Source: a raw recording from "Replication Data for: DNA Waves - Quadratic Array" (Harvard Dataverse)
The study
Cell-free polymer physics. Solutions of purified, stained DNA are driven by pressure through a square array of fixed micropillars and filmed. DNA length (1 to about 166 kbp), concentration, buffer and pressure vary between recordings. Nothing is alive or enzymatically active.

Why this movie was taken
It is one of many conditions, not chosen for what it shows, and may be uneventful. Here 5 kbp DNA at 422 ng/uL in 5x TE with beta-mercaptoethanol (inferred 3%) is driven at a nominal 10 mbar; when pressure was switched on or off is unknown. Single panel, widefield, 10x, mid-array (inferred from file name). Grey is DNA-bound dye (YOYO-1 per the paper); brightness roughly follows local DNA amount and illumination. Pillars (pitch about 18 µm) and walls are dark. About 1.60 µm per pixel (inferred). 225 frames, 42.1 ms apart, 24.54 to 33.97 s into a 120 s recording; exposure 19 ms; pairs of raw frames averaged. Contrast is fixed within this movie (gamma 0.8) and not comparable with others. Single molecules are not resolved, flow direction is not recorded, and fluid can pass several pillars between frames.

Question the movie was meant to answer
How is DNA fluorescence distributed among the pillars at this pressure, and does it change over time?

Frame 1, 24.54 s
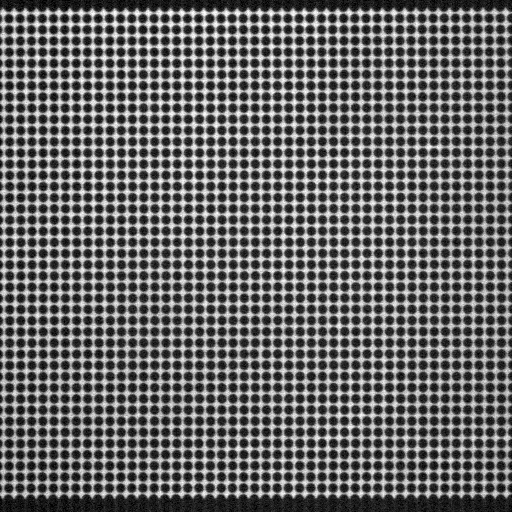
The system is a crowd of purified 5 kbp DNA coils suspended in buffer and pushed through a square lattice of fixed pillars between two side walls. Each molecule is about 1.7 µm long when stretched, and its relaxed coil is probably a few tenths of a micrometre across, far smaller than the gaps. At 422 ng/µL the coils are probably just around the concentration at which they begin to overlap: scaling down from reported overlap values for 48.5 kbp DNA of 50 to 100 µg/mL (PMC6465312, PMC10893274), I estimate one to three times overlap at most, below the roughly six-fold at which DNA entangles (PMC6432451). Flow squeezes and stretches the coils between pillars, while thermal motion recoils them, probably within milliseconds to tens of milliseconds. In other polymer solutions, elastic stress can build up and destabilise flow through such arrays when stretching outpaces recoil. The movie tests whether short DNA at 10 mbar stays evenly spread or collects into denser and sparser regions.

At this moment the DNA appears evenly distributed: every interstitial space is filled, with no bands, depleted zones or pillar-bound clumps. The wider junctions between four pillars look brighter than the narrow gaps, most likely because blur from the dark pillars dims the gaps, so this need not mean accumulation. A smooth fall in brightness of several percent toward both ends of the view and toward one side wall is probably illumination. A uniform solution carries no visible tracer, so one frame cannot show whether it is flowing.

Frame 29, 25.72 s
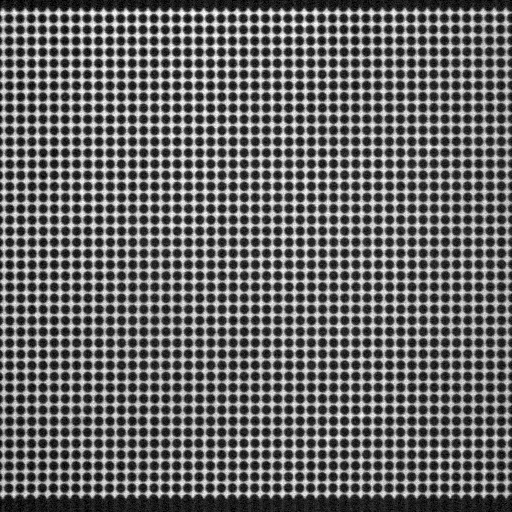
The DNA solution is flowing, yet the DNA stays evenly spread over these 1.2 s. A faint part of the grain drifts together along the lanes parallel to the side walls, all one way, at roughly 0.1 mm/s, so the coils pass about eight pillars in this time. Every space between pillars remains filled, and no dense band, depleted lane or pillar-bound clump forms or passes through.

This interval probably spans tens or more coil relaxation times, so each molecule could have stretched and recoiled repeatedly on its way. Diffusion is an unlikely reason for evenness across the whole array: I estimate that a 5 kbp coil wanders only a few micrometres in this time, less than one pillar pitch. More likely, nothing is gathering the DNA in the first place, as expected if short coils recoil too quickly, at this modest speed, to store much elastic stress.

The slight dimming toward the ends stays in place while the fluid moves, which favours uneven illumination over a DNA gradient carried by flow.

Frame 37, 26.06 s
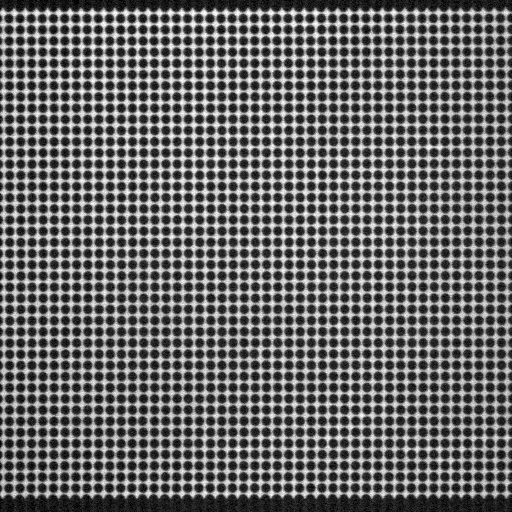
The DNA solution keeps moving along the lanes at about 0.1 mm/s, roughly two pillar pitches in this third of a second, without changing its distribution. The coils still fill every space between pillars evenly, from wall to wall. Most of the grain in the junctions is redrawn from moment to moment as noise would be, but a faint part of it shifts along the lanes with the flow.

This closer sampling adds one limit: no dense or depleted patch spanning several pillars appears even briefly. A patch three pillars wide and about 3% denser should already stand out in one frame, and at this speed it would take seconds to leave the view. Weaker or smaller patches could still escape notice. DNA also shows no build-up on the pillars, which argues against appreciable sticking or trapping over this interval. The simplest reading remains that these short coils recoil too fast, relative to this flow, to organise one another.

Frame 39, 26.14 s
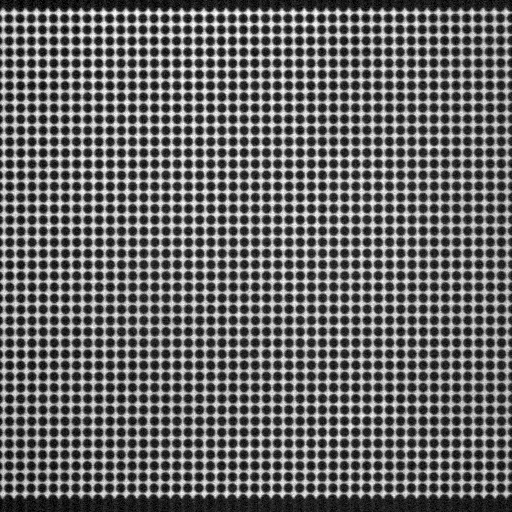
The DNA solution shows no visible change over these 84 ms. Coils still fill the spaces between pillars evenly from wall to wall, and even where the signal varies most, the differences are fine grain rather than a patch that persists.

This interval is short enough to separate the ways a pattern could vanish. I estimate that a 5 kbp coil diffuses less than about a micrometre in this time, so diffusion could not erase a dense patch one or more pillars wide. Nor could flow remove it: at the 0.1 mm/s or so of the preceding second, the fluid moves only about 8 µm, half a pillar pitch. A patch would therefore still be here, almost in place. None is, which makes it more likely that DNA is not being concentrated at this scale. The interval is too brief to reveal the slow drift by itself.

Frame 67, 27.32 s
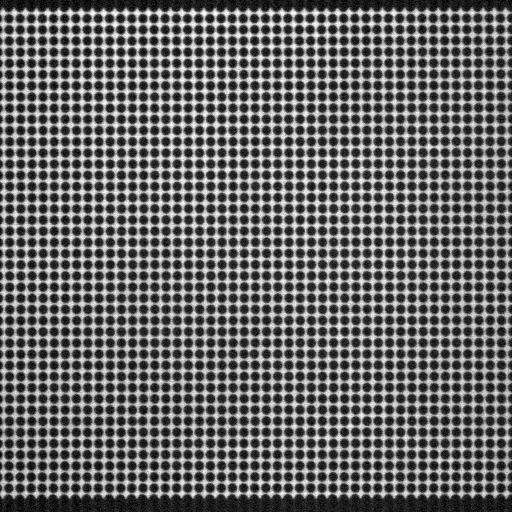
The DNA solution keeps streaming along the lanes at about 0.1 mm/s over this further 1.2 s, in the same direction as before, and its distribution does not change. Coils still fill the spaces between pillars evenly from wall to wall, and no dense or depleted region appears or grows; only the faint part of the grain travels.

The overall brightness also holds steady, so neither the amount of DNA in view nor its dye labelling shifts detectably. The flow probably helps, because a moving solution keeps bringing in fresh, less-exposed molecules, although beta-mercaptoethanol is added to slow bleaching and a second or so may be too short for a measurable loss in any case. Nearly 2.8 s of evenness in a moving solution is still best explained by short coils that recoil before neighbouring molecules can build up collective stress, but this remains an inference.

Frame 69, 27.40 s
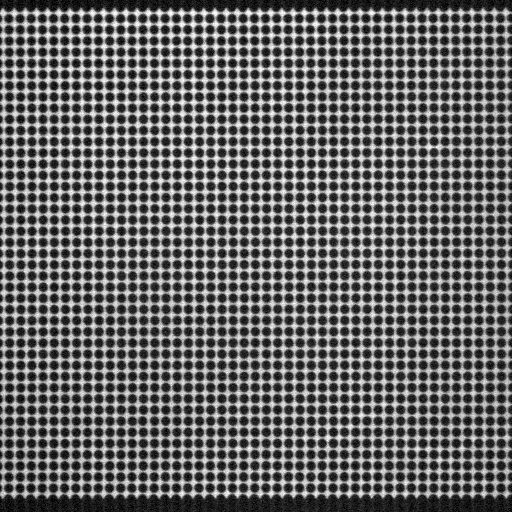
The distribution of DNA did not visibly change over these 84 ms. Coils still fill the spaces between pillars evenly from wall to wall, and most of the fine grain in the junctions is replaced from moment to moment without forming a patch that lasts.

The grain is unlikely to be molecules clustering. At this concentration I estimate roughly 80 DNA molecules per cubic micrometre, so even a single pixel probably averages over one or two thousand in a channel about 11 µm deep, the depth reported for similar arrays (PMC10893274). Random comings and goings of coils should then alter local DNA by only about 2%, and blur and overlap between neighbours would damp this further. The grain is larger, about 7% in the junctions, so detector and photon noise make up most of it. The faint share that has drifted along the lanes over the preceding seconds is probably these small number differences carried with the fluid. A genuine dense patch would need many molecules gathered together by flow, and this interval shows none.

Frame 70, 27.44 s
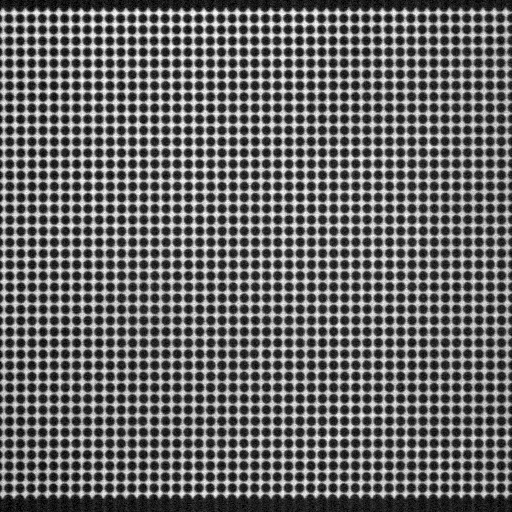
The DNA solution did not visibly change over this single step of 42 ms. Coils still fill the spaces between pillars evenly from wall to wall, and the fine grain in the junctions is redrawn without any dense or depleted patch persisting or growing.

These are consecutive frames, so this is the shortest interval the movie offers. Each frame averages two 19 ms exposures and so collects light for most of the 42 ms. At the drift of about 0.1 mm/s in the preceding seconds, fluid moves only some 5 µm in that time, less than a third of a pillar pitch, so a patch several pillars wide would hardly be smeared. One that formed and dispersed within the step would be diluted rather than missed. The step is probably comparable to or longer than a coil's recoil time, so stretching and recoil of individual molecules are averaged away. What the evenness does argue against is strong collective concentration of DNA that outlasts single-coil recoil.

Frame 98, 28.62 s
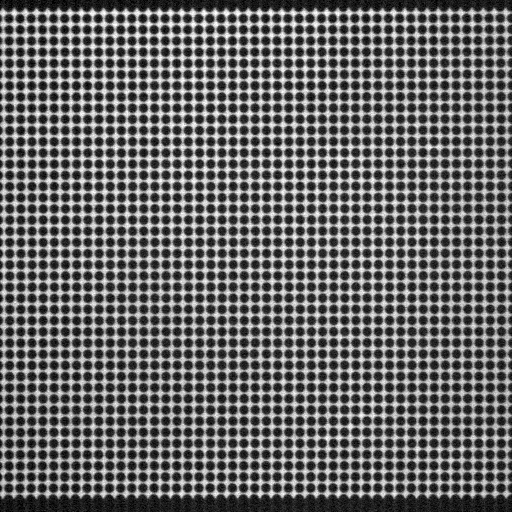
The DNA solution keeps flowing along the lanes, at a little over 0.1 mm/s, and its distribution did not visibly change over this 1.2 s. Coils still fill the spaces between pillars evenly, and no dense or depleted patch forms or persists; apart from the faintly drifting texture, the differences are only shifting grain.

The side walls offer a separate check. In other flowing polymer solutions, coils can drift across the stream, leaving layers near walls depleted or enriched. Here the signal is several percent brighter beside one wall and dimmer beside the other, as smooth uneven illumination would give, and both levels stay fixed relative to the interior, so no such redistribution is progressing at a scale of a pillar pitch or more. A thinner layer, only about a coil wide, would be far below what this objective resolves, and a profile already settled before the movie would also look constant.

About 4 s of evenness in a flowing solution is consistent with coils that recoil too fast to organise their neighbours.

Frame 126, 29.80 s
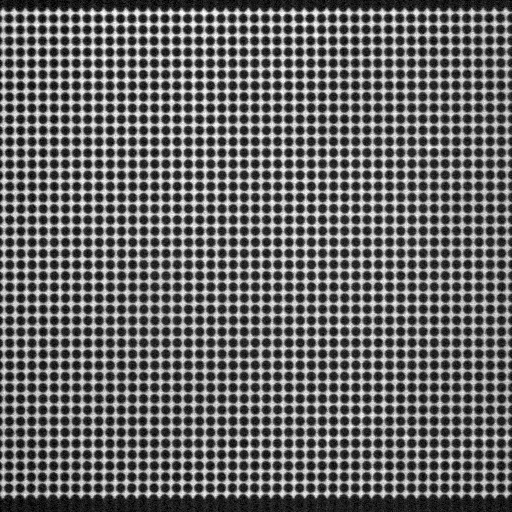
The DNA solution keeps flowing along the lanes at about 0.1 mm/s, and its distribution did not visibly change over this 1.2 s. Coils still fill the spaces between pillars evenly from wall to wall, and no dense or depleted patch forms or persists.

The space around each pillar gives one further check. In other flowing polymer solutions, molecules can stretch strongly just behind an obstacle, where fluid nearly stops and then accelerates away, and elastic stress there can leave an uneven wake or a stagnant pocket. Here the upstream and downstream sides match to well under one percent on average, so no pillar-scale wake has formed although fluid is passing. Short coils probably recoil before this local stretching can redistribute DNA, and the flow is slow enough to make that easy. A wake only a micrometre or two wide would be blurred away at this magnification, and stretching without a change in concentration would probably leave little trace.

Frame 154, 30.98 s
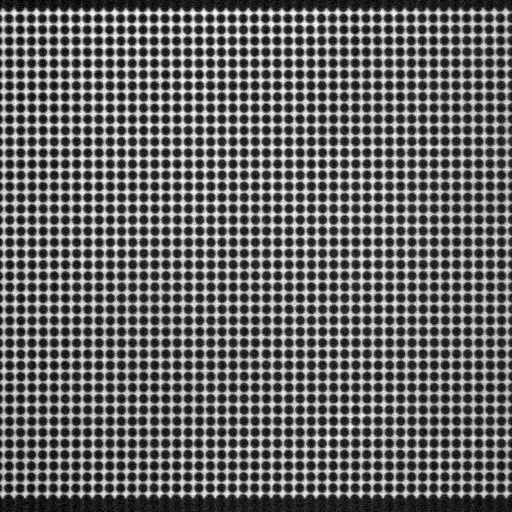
The DNA solution keeps streaming along the lanes at roughly 0.13 mm/s over this 1.2 s, with no change in its distribution. Coils still fill the spaces between pillars evenly from wall to wall, and no dense or depleted patch persists.

The explanation I have favoured, fast recoil, can now be compared with the flow. Scaling down from relaxation times of longer DNA gives a few milliseconds for a dilute 5 kbp coil, or a few tens of milliseconds if I start from the 1.43 s reported for 48.5 kbp DNA by a group using similar arrays (PMC10893274). Sustained stretching would then need deformation rates of about thirty to a few hundred per second. Fluid at about 0.1 mm/s that speeds up and slows down over half a pillar pitch is stretched at only about ten per second. Most coils should therefore stay nearly relaxed as they pass, although shear close to pillar surfaces could be stronger. In arrays of triangular pillars, waves of 48.5 kbp DNA appeared only when flow outpaced relaxation by about 100-fold or more (PMC10603618), far from this condition. Evenness over 6.4 s is what such slow driving predicts.

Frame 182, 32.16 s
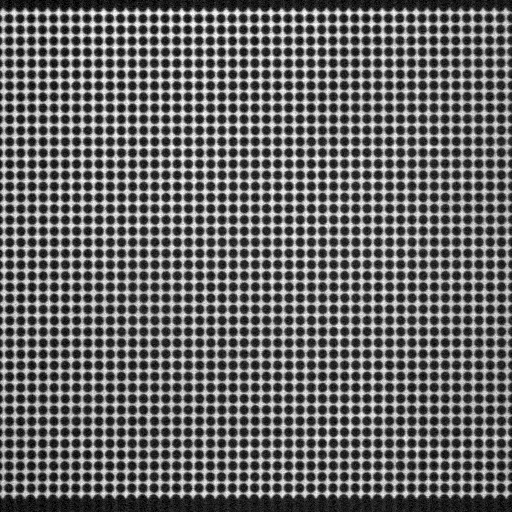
The DNA solution keeps flowing the same way along the lanes, at about 0.1 mm/s, and its distribution did not visibly change over this 1.2 s. Coils still fill the spaces between pillars evenly from wall to wall, and the differences, even where they are largest, are fine grain with no dense or depleted patch that persists.

The evenness, now 7.6 s long, also bears on how the molecules interact. DNA carries a strong negative charge, and 5x TE supplies buffer ions and EDTA, which binds divalent metals, but no listed condensing agent. The coils should therefore repel one another weakly at short range and have little tendency to aggregate, and no lasting bright clump appears in the junctions or on the pillars. Any gathering of DNA would probably need flow to work against this repulsion and the osmotic cost of crowding. No such gathering is visible, most likely because the flow is slow compared with the coils' recoil.

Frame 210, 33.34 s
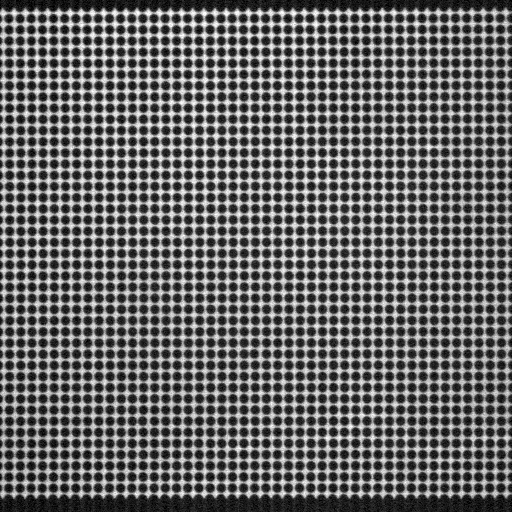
The DNA solution keeps flowing along the lanes at about 0.1 mm/s, and its distribution did not visibly change over this 1.2 s. Coils still fill the spaces between pillars evenly from wall to wall, and even where the signal varies most, the differences are fine grain with no dense or depleted patch that persists.

The evenness now spans 8.8 s, long enough for the lanes to have moved about 1 mm of solution past the pillars, slightly more than the length in view. Most DNA now in the lanes therefore entered after the movie began, and it arrived as evenly spread as the DNA it replaced. Diffusion cannot have smoothed it on the way, since I estimate that a coil wanders less than about one pillar pitch in this time and that erasing a pattern 10 pillars wide would take tens of minutes or more. Either no such pattern formed upstream, or it was mixed away before reaching this part of the array. The simplest reading is still that these short coils were not gathered at this speed.

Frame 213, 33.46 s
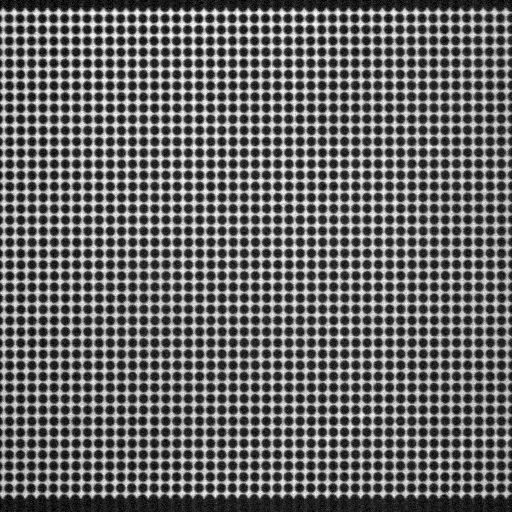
The DNA solution did not visibly change over these 126 ms. Coils still fill the spaces between pillars evenly from wall to wall, and the differences are fine grain, with no dense or depleted patch.

The length of the array in view puts a limit on what flow could have hidden. About 46 pillars span roughly 0.8 mm, and at the 0.12 mm/s or so of the preceding second the fluid in the lanes shifts by less than one pillar pitch in this interval and needs about 7 s to cross the view. A lasting patch several pillars wide would therefore appear in well over a hundred successive frames and would hardly smear within any of them. Fast passage cannot explain the missing patches. Coils that recoil quickly in a slow flow remain the best explanation.

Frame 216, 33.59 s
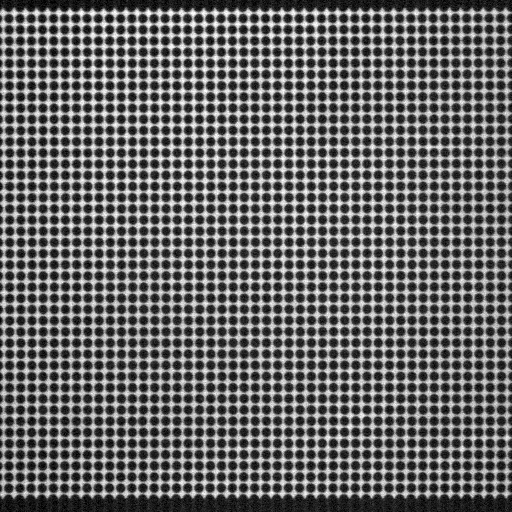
The DNA distribution did not visibly change over these 126 ms. Coils still fill the spaces between pillars evenly from wall to wall, and most of the fine grain is redrawn each frame without leaving a dense or depleted patch, while a faint part moves on along the lanes.

The lattice itself offers one more check. Taken over the preceding nine seconds, the solution runs mainly along the open lanes parallel to the side walls, where the faint texture advances at about 0.1 mm/s, while the texture in the fluid sheltered between successive pillars in a row stays almost in place. In principle, coils could drift out of the strongly sheared lanes and collect in these quiet pockets. Here the DNA signal in the pockets does not rise or fall relative to the lanes, so no such exchange is detectably progressing, though a balance already reached would look just as steady. Short coils that recoil quickly probably have little tendency to migrate this way.

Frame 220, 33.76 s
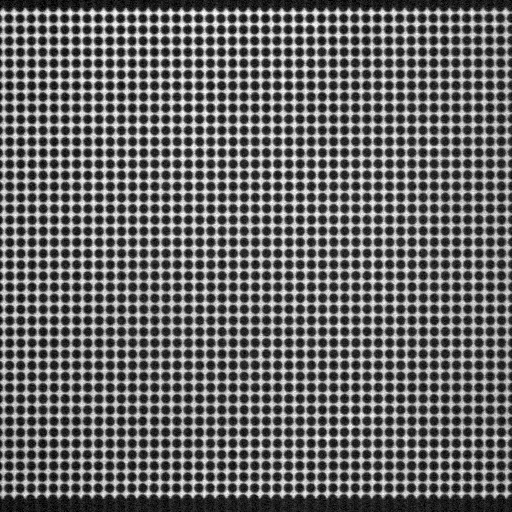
The DNA distribution did not visibly change over these 168 ms. Coils still fill the spaces between pillars evenly from wall to wall, and the grain in the junctions shows no dense or depleted patch that persists.

The evenness now covers 9.2 s, and DNA length offers a way to test the explanation I favour. Relaxation time rises steeply with length, so a dilute 166 kbp molecule should recoil in roughly half a second to a second, a few hundred times more slowly than these 5 kbp coils, and crowding would lengthen that further. At the 0.1 mm/s or so of the preceding seconds, such molecules should stretch as they pass the pillars. Length also matters directly: a group using similar arrays reports no waves when the DNA's stretched length is shorter than the spacing between pillar rows (PMC10893274), and these molecules reach only about a tenth of the 18 µm pitch. Longer DNA would change both recoil time and reach, so length alone could not tell them apart; slowing recoil of the same 5 kbp DNA with a thicker solvent, or changing the pillar spacing, could.

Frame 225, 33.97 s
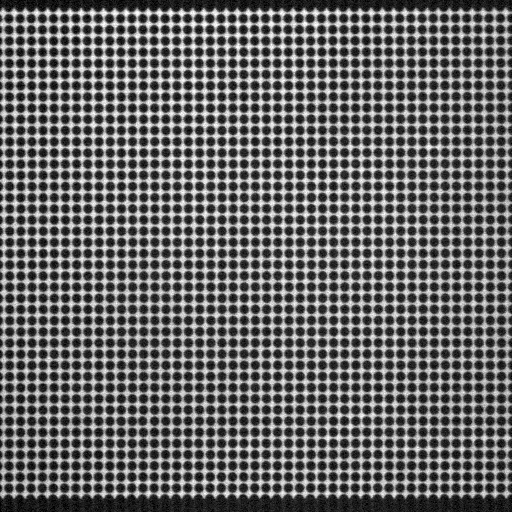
The DNA solution keeps flowing along the lanes, and its distribution did not visibly change over these last 210 ms. Coils still fill the spaces between pillars evenly from wall to wall, and most of the fine grain is redrawn each frame without leaving a dense or depleted patch.

The movie's answer is therefore that 5 kbp DNA stays evenly spread and steady at the scale of a pillar or more for all 9.4 s, while the solution streams past at about 0.1 mm/s, enough to renew the fluid in the lanes about once. My best guess is still that barely overlapping coils, probably recoiling in milliseconds to tens of milliseconds and far shorter than the pillar spacing, do not build up enough collective stress to gather one another at this speed. Which of these matters most is untested here. This is also under a tenth of the 120 s recording, so slower organisation, or behaviour under pressure applied at another time, lies outside what these frames can exclude.

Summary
Purified 5 kbp DNA coils, each probably a few tenths of a micrometre across, fill a square lattice of fixed pillars. At 422 ng/µL I estimate that they barely to modestly overlap and are not entangled. When driven they should stretch in the gaps and recoil, probably within milliseconds to tens of milliseconds. In other polymer solutions, elastic stress that builds faster than it relaxes can destabilise flow.

Here the DNA stayed evenly spread from 24.54 to 33.97 s while the solution flowed. A faint texture, probably small differences in the number of molecules, travelled one way along the open lanes at roughly 0.1 mm/s throughout, while fluid sheltered between pillars stayed almost in place. DNA filled every space from wall to wall, with no band, depleted lane, wake or pillar-bound clump. Most of the grain was redrawn between frames, as noise would be. Junctions looked brighter than gaps, probably because blur from the pillars dims the gaps. At this speed the pillars deform the fluid at only about ten per second, probably too slowly to keep such quick coils stretched, and this is my preferred explanation.

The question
DNA fluorescence is distributed evenly among the pillars at the scale of a pillar pitch or more, apart from fixed dimming of several percent toward both ends and one side wall that is probably illumination. It does not change over time: total brightness is flat to about 0.1%, and averaged over about 0.6 s, broad patterns stay within about 0.3%, the noise level. The same measure does show a pattern where one exists: with this solution at a nominal 500 mbar, stripes about 2% denser and sparser lie along the flow and change over seconds, though they are hard to see by eye. The movie therefore answers clearly for this window and scale. Weaker or sub-pillar fluctuations could escape notice, most of the 120 s recording is unseen, and the pressure actually applied at this moment is not shown.

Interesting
Flow in lanes and near-stillness between pillars leave the DNA equally dense in both. I am confident of the contrast in motion, less so of the exact speed, which is averaged through the channel depth and relies on an inferred pixel size. Tracer beads would measure it properly. The recording labelled 25 mbar drifts at only a few micrometres per second, so the nominal pressure alone does not predict the flow.

DNA brightness holds steady under nearly continuous exposure. Flow renews the fluid in the lanes about once in 9 s, which probably helps, but beta-mercaptoethanol may also limit bleaching. Bleaching a spot, with pressure on and off, would separate replacement from protection.

DNA does not visibly build up on pillars or beside walls. Charge repulsion may keep short coils from sticking, but coil-thick layers would be unresolved and earlier coating would look constant. Rinsing with dye-free buffer would test for adsorbed DNA.

No pillar shows a consistently dense or sparse side. Two explanations compete: 5 kbp coils recoil before local stretching redistributes them, or they are simply too short to link neighbouring pillars, since no waves are reported for DNA shorter than the row spacing (PMC10893274). My confidence in either is low. Slowing recoil with a thicker solvent, and separately changing the pillar spacing, would tell them apart.

